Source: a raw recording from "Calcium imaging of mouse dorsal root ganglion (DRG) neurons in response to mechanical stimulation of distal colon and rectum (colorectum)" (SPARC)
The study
The authors image dorsal root ganglia (DRGs) still connected to the colorectum ex vivo, apply mechanical stimuli (distension, mucosal shear) and then chemicals, and ask which sensory neurons respond and in which ganglia they lie.

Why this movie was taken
It is one of many recordings, not selected for its content, and may be uneventful. It shows the L6 DRG of one male mouse (26.4 weeks, zymosan group). The stimulus, read from the file name, is mucosal shear (fluid flow along the colorectal lining); onset times are not recorded. VGLUT2 sensory neurons express GCaMP6f (brighter when calcium rises); only a small share of them serve the colon. Widefield. Top: fluorescence as deposited, reduced in size. Bottom: same field, aligned, showing each spot's rise over baseline relative to its surroundings (black none, white 4%), lightly smoothed; it hides field-wide changes, and movement, focus shifts or debris can light it up. Rings or crescents there during tissue shifts are probably dust on the optics. 175 frames, one in 12 of 2100 kept, spanning about 35 s (timed from the mouse's other recordings), so brief events may be missed. Scale not recorded.

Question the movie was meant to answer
Do any neurons in this ganglion change calcium during mucosal shear, and if so, which and when?

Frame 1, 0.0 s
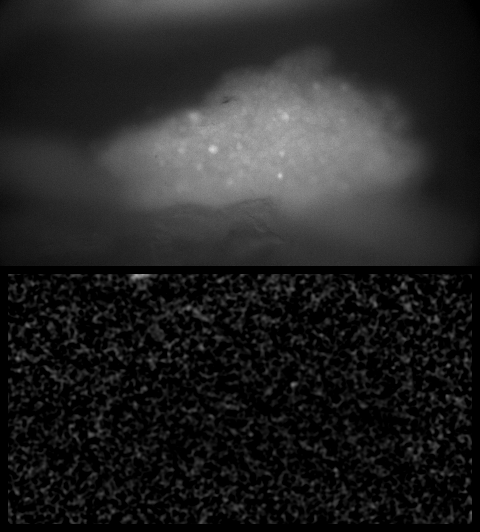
The L6 dorsal root ganglion houses the cell bodies of sensory neurons, each with one axon that splits into a branch to the periphery and a branch to the spinal cord. In mice, colorectal afferents at this level travel mainly in the pelvic nerve, and some have endings in or near the mucosa that detect light shear. Shear is thought to open mechanically gated channels in those endings. If spikes follow and invade the soma, voltage-gated calcium channels open and GCaMP6f brightens within a fraction of a second, then fades more slowly. The soma therefore reports firing that began centimetres away, and only the few neurons serving the colon should respond.

The ganglion now looks quiet. Its packed neurons give a diffuse glow, blurred by out-of-focus cells, with a handful of brighter somata scattered through it. Their brightness alone does not mean they are firing: more indicator, higher resting calcium, poor cell health or a position nearer the focal plane could each explain it. The rise-over-baseline map is almost all noise. One faint spot lies near a bright soma in the upper middle of the ganglion, too weak to call a response, and the stronger patch at the field's edge lies outside the ganglion, so it is probably tissue movement.

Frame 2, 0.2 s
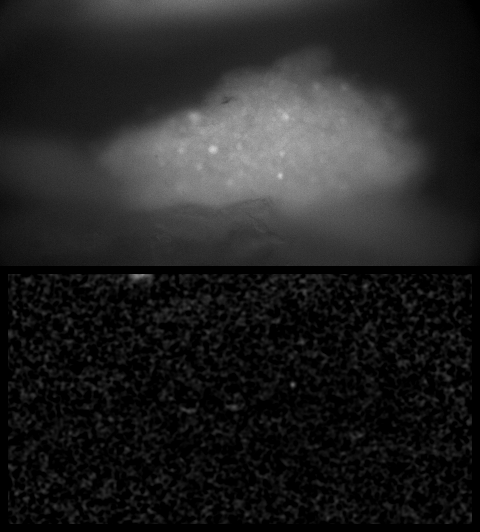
The ganglion stays essentially silent over this fifth of a second, with no soma showing a clear calcium rise. The one candidate, the faint, compact spot beside the bright soma in the upper middle, has stayed in place but is weaker, down from about 2.4% to 1.4% above its baseline. A neuron starting to fire would usually add calcium with each spike faster than GCaMP6f could clear it, so its signal should climb. A falling signal would fit calcium being cleared after a spike just before the recording began, although one step this small is close to the noise. The ganglion has hardly moved between the two frames, so a tissue shift is a weaker explanation.

Two faint matching crescents can now be made out in the left half of the ganglion; their arc shape suggests dust on the optics, not filled cell bodies. Nothing yet shows that shear has begun or that it has reached any colonic afferent here.

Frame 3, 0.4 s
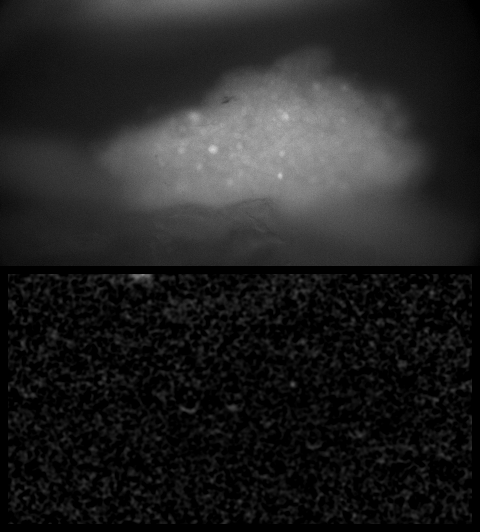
The ganglion's neurons remain quiet, and the one candidate has weakened: the small spot beside the bright soma in the upper middle is slightly fainter than at 0.2 s. A soma receiving a spike train would be expected to gain calcium over this time, so there is no sign of sustained firing. Decay after a single earlier spike would look like this, though the drop is within the flicker between frames.

The ganglion is holding still, so refocusing or misalignment is unlikely to be driving the change. The crescent in its left half is now easier to see, and a similar faint arc has emerged from the noise in the lower part to the right of centre. Such hollow arcs fit dust fixed on the optics, whereas calcium entering a neuron would fill its cell body. With neither movement nor a new calcium rise, there is no sign here that flow in the attached colorectum has started.

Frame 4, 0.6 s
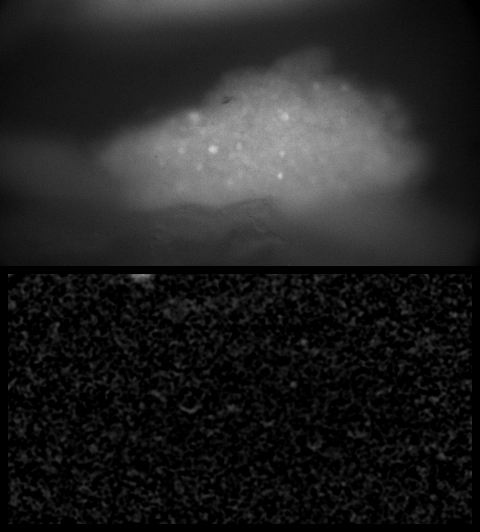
The ganglion's neurons are still quiet at 0.6 s, and no new cell body shows a calcium rise that stands clear of the noise. The candidate beside the bright soma in the upper middle remains in place but has weakened steadily since the first frame, to roughly 60% of its starting signal. Repeated spiking would make it climb. A slow fall with the ganglion holding still fits a small neuron clearing calcium after a spike before the recording, better than it fits misalignment at the edge of the bright cell, but the signal is too small to be sure.

A second faint spot stands out higher in the ganglion, but it is close to the background flicker, so it needs to persist or grow before it counts as a neuron responding. The crescent in the left half remains hollow, which again fits dust rather than a calcium-filled soma. There is still no evidence that shear has driven any afferent here.

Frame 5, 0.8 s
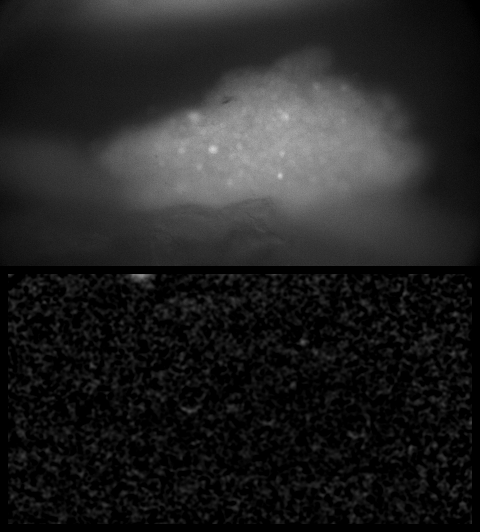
One small neuron, beside the bright soma in the upper middle, is probably finishing a calcium transient that began before the recording. Its signal has roughly halved since the first frame and is now nearing background while the ganglion holds still. In mouse DRG somata GCaMP6f usually returns to baseline within 1–2 s of a spike (PMC6513768), so this pace suits one or a few earlier spikes and argues against continued firing. With its onset unseen, it remains a weak candidate.

The faint spot high in the ganglion that stood out at 0.6 s has held its place, and is at most marginally brighter. It is compact, as a small soma would be, so one or a few spikes could explain it. But it lies toward the ganglion's noisier upper edge, and no distinct soma brightens there in the fluorescence itself. The crescents remain hollow, again fitting dust. No shear response can be assigned to any neuron yet.

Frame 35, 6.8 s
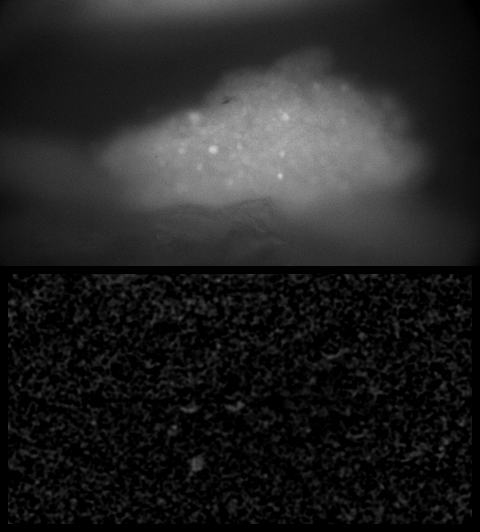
One small neuron in the ganglion's left half has fired repeatedly since 0.8 s, the first convincing calcium response. Its soma brightened from about 3.4 s, rose in separate steps that peaked near 3.6, 4.6 and 5.4 s at about 4% above baseline, and has largely cleared by 6.8 s. In mouse DRG a single spike usually adds more than 3%, recovers in 1–2 s, and sums with the next spike if it follows soon enough (PMC6513768), so a short series of spikes fits well. The ganglion held still through all three rises, so refocusing does not explain them.

A second neuron, low on the opposite side of the ganglion, gave a weaker rise at 4.4 s. Near the lower margin a broader, filled site rose gradually from about 4.5 s to nearly 2%, and persists at 6.8 s. It could be an out-of-focus neuron, but its clearest rise, at 6.0 s, coincides with a sudden displacement of the ganglion, so movement remains possible there.

That displacement, about a tenth of a soma's width, is the first sign of a mechanical disturbance and may mark the start of the stimulus. If so, the left neuron began firing before it, which would suggest spontaneous activity.

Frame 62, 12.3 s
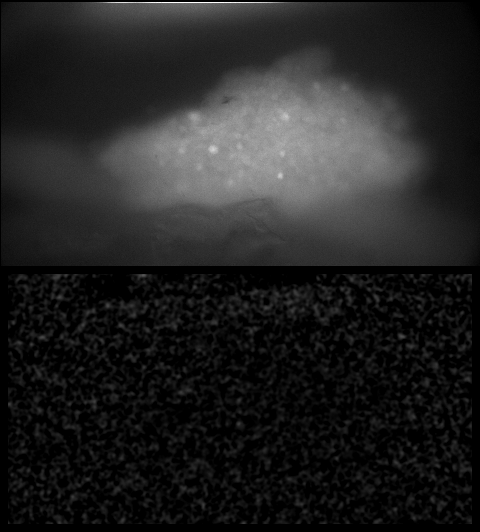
Several small neurons have given brief calcium transients since 6.8 s, although the ganglion is close to rest again at 12.3 s. A neuron low on the right rose by about 3% at 8.6 s and cleared within a second. A small neuron near the centre flickered at 8.6 s, then rose by about 3% at 10.3 s and again at 11.5 s before fading. A neuron above and right of centre gave a brief rise at 11.3 s, and a weaker one near the upper rim at 7.2–8.6 s is probably another. Each is confined to one compact site and has its own timing, which fits separate neurons each firing one or a few spikes.

The left neuron has returned to baseline. The broad site near the lower margin faded slowly over about 4 s, too gradually for one spike to explain; weak continued firing or settling tissue could.

The ganglion has begun to jitter from side to side since about 8 s. A disturbance carried from the colorectum is likely, possibly the shear itself, but its onset is not recorded. Movement alone should not lift single small somata at different moments, so these rises are probably neuronal, yet firing driven by shear cannot be separated from spontaneous firing.

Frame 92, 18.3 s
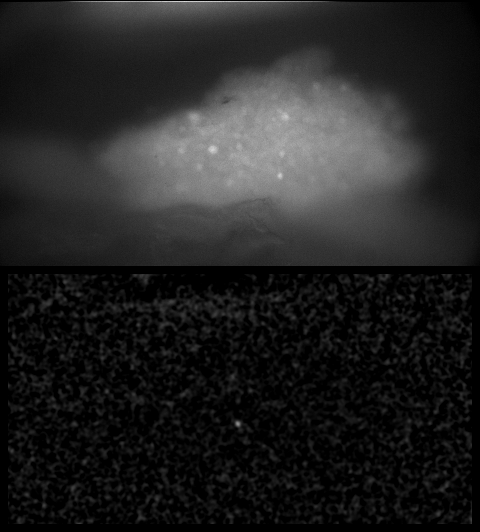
One small neuron near the ganglion's centre has been the most active cell here, with two bouts of firing. After a brief rise at 12.5–12.7 s it began to climb at 13.5 s, rose in uneven steps to nearly 6% above baseline at 15.3 s, and was back near rest by 16.7 s. It rose again at 17.7 s and is still about 3% up at 18.3 s. Calcium transients in DRG somata sum when spikes come faster than about one every 2 s (PMC6513768), so the stepwise three-second rise fits a run of spikes arriving before GCaMP6f could recover. The site is the same one that faded between 11.5 and 12.3 s.

The tissue is still jittering, and a faint arc appeared just above the cell at 17.7–17.9 s. But the jitter is present throughout, while this soma rises and falls over seconds, so movement explains it poorly. In other recordings from this mouse the same cell brightens too, staying in register with the ganglion when the field is displaced, as a neuron would and dust would not.

The neuron low on the right also fired briefly near 14.8 s, but most neighbours stayed quiet, as expected if few neurons are being driven. This recording alone cannot tell whether shear or spontaneous firing is responsible.

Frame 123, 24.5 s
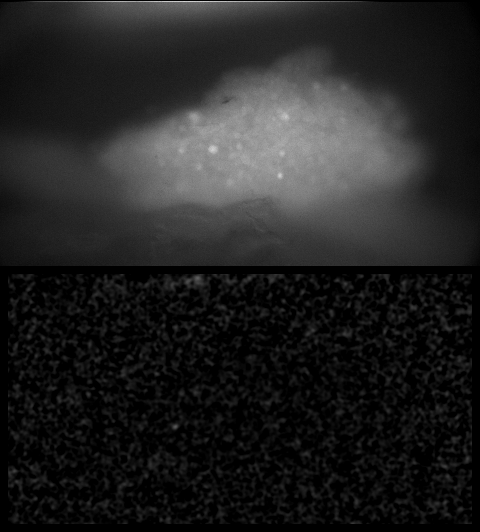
Two small neurons have fired since 18.3 s, and both are clearing calcium by 24.5 s. The left-half neuron that was active at 3.4–6.8 s came up again from 20.7 s, held near 3%, then climbed to over 5% above baseline at 22.7 s before declining to about 2% now. That is a bout of nearly 4 s, as repeated spikes would give, followed by a decay of one to two seconds as GCaMP6f recovers. The neuron above and right of centre behaved differently: it rose abruptly at 23.5–23.9 s to about 5% and had almost cleared by 24.3 s, fitting one or a few closely spaced spikes. A third, low on the right, gave a smaller rise at 23.3 s.

The central neuron had returned to baseline by 18.9 s and stayed there for most of the interval, so the cells take turns instead of rising together. The ganglion's jitter continues, but a shared movement would not give three cells three different time courses.

None of these cells stands out as a bright soma at rest, yet each shows a clear rise in its own fluorescence. Different cells active at different times could reflect scattered spontaneous firing or afferents responding to shear at different moments.

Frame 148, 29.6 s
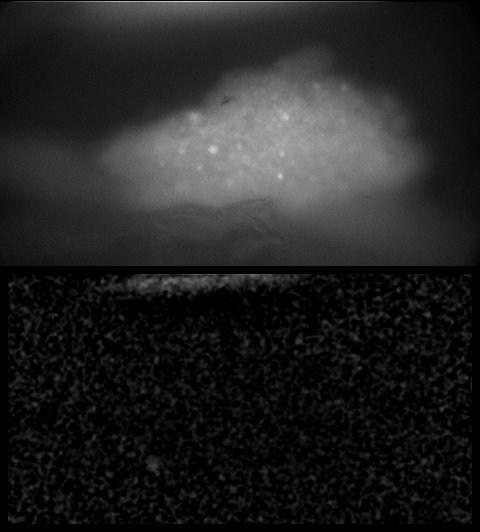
The neuron above and right of centre has fired again, twice in quick succession: it rose by about 3.5% at 25.9 s and nearly 5% at 26.6 s, clearing within about a second each time. These repeat its transient at 23.9 s and suit short bursts of spikes. The central neuron also gave a smaller transient, about 3% at 28.2 s. The left-half neuron finished its slow decline to baseline.

A broad, faint site in the lower left rose by about 1.5% at 24.7–25.5 s and again from 28.8 s, and is still present at 29.6 s. It lies further toward the ganglion's tapered end than the broad site of 6.8 s, so it is a different place, perhaps another out-of-focus neuron firing at a low rate. It lies near the tissue fold and is weak, so a local focus change remains possible.

The ganglion's jitter has died away by about 29 s, and the tissue beyond its upper side has settled brighter than before. The mechanical disturbance has therefore probably ended or steadied; if it reflects shear, the firing at 25.9–28.2 s fell in its last part. That is a guess, since the stimulus time is not recorded.

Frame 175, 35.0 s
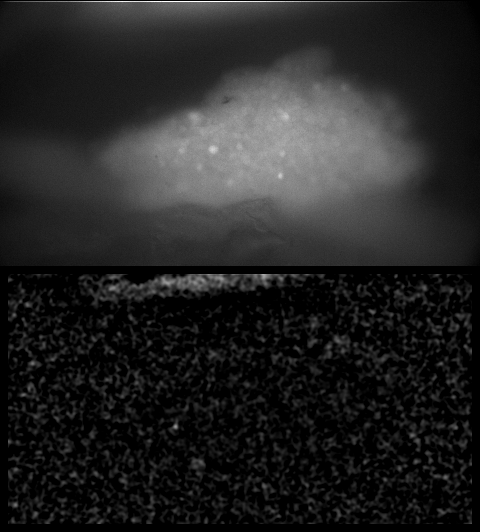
The left-half neuron has begun a third calcium rise, reaching nearly 3% at the last frame after starting at 34.6 s. It is the same small site that fired from 3.4 s and 20.7 s, so this is probably one cell firing in separated bouts; the decay falls beyond the recording. The central neuron gave more transients of 2–3% at 30.2 and 31.2–32.0 s, and the neuron above and right of centre a brief one at 33.2 s.

The broad site near the lower margin rose from about 31 s, peaked at a little over 2% near 33 s and remains up. It matches the broad site of 6.8 s, not the one at 29.6 s, which has faded. An out-of-focus neuron firing steadily could do this; a slow change of tissue position could too, as the ganglion rested in a similar place on both occasions.

The ganglion is now nearly motionless, and the brighter tissue above it holds steady, so movement is a poor explanation for the compact rises. Firing that continues after the jitter has stopped also loosens its link to that disturbance.

Overall, a few neurons fired at different times with no coordinated recruitment. With no shear onset, none can be called a colonic afferent responding to shear.

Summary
Sensory neurons in the L6 ganglion carry signals from the periphery to the spinal cord. If shear excites a colonic ending, spikes that invade the soma admit calcium and brighten GCaMP6f. Across 35 s most of the ganglion stayed at rest, but four small neurons fired repeatedly. The left-half neuron was active at 3.4–7 s, 20.7–25 s (peak about 5%) and from 34.6 s. The central neuron was the busiest, with transients from 8.6 s, a sustained bout at 13.5–16.5 s peaking near 6%, another at 17.7–18.5 s, and smaller ones near 28 and 30–32 s. The neuron above and right of centre fired near 11.3, 23.9, 25.9, 26.6 and 33.2 s, and one low on the right near 4.4, 8.6, 14.8 and 23.3 s. A further weak spot was already decaying at the start. Two separate broad sites in the lower left rose by only 1.5–2%.

The ganglion held still until 6.0 s, jumped slightly, jittered sideways from about 8 to 29 s, then settled. The compact rises do not follow this movement: they fit summed spikes in DRG somata, where one spike usually adds over 3% and recovers within 1–2 s (PMC6513768). The broad sites are less secure.

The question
The movie answers this partly. Yes, a few neurons change calcium during the recording, at the times above, with no coordinated recruitment. Whether shear caused it is not shown. If the jitter marks the stimulus, which is a guess, the left and low-right neurons fired before it and the left, central and upper-right neurons fired after it. The central cell was most active early in that period, so it is the best candidate for a response. But the central and low-right cells also fire at varied times in this mouse's other shear and distension recordings, including before the tissue moves. Mucosal afferents are generally silent at rest and burst briefly when the mucosa is stroked (PMC6288476), so ongoing firing is the likelier reading for these cells. No neuron can be named as a shear-responsive colonic afferent, and this does not show that L6 lacks them.

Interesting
1. The left-half neuron fired in three bouts, starting about 17 and 14 s apart, the first before any tissue movement. It is probably spontaneously active. Confidence that it is a neuron is high, and that it is spontaneous moderate. Test: record for minutes without stimulation, then block the pelvic nerve; firing that stops began in the periphery, firing that persists arose in or near the ganglion.

2. The central and low-right neurons recur in other recordings of this ganglion under both shear and distension. They could be sensitised afferents in a zymosan-treated mouse, or neurons that do not serve the colon. Spontaneous DRG firing that arises in inflamed tissue has been imaged in other mice (PMC11017743). Confidence is high that they recur, low in the cause. Test: compare with untreated mice and trace neurons back from the colon.

3. The brightest somata stayed within about half a percent while dim ones fired, so resting brightness did not predict activity. They may be silent neurons with abundant indicator, or damaged cells with high resting calcium. Confidence in their steadiness is high, but low in the cause. Test: depolarise with potassium and stain for viability.

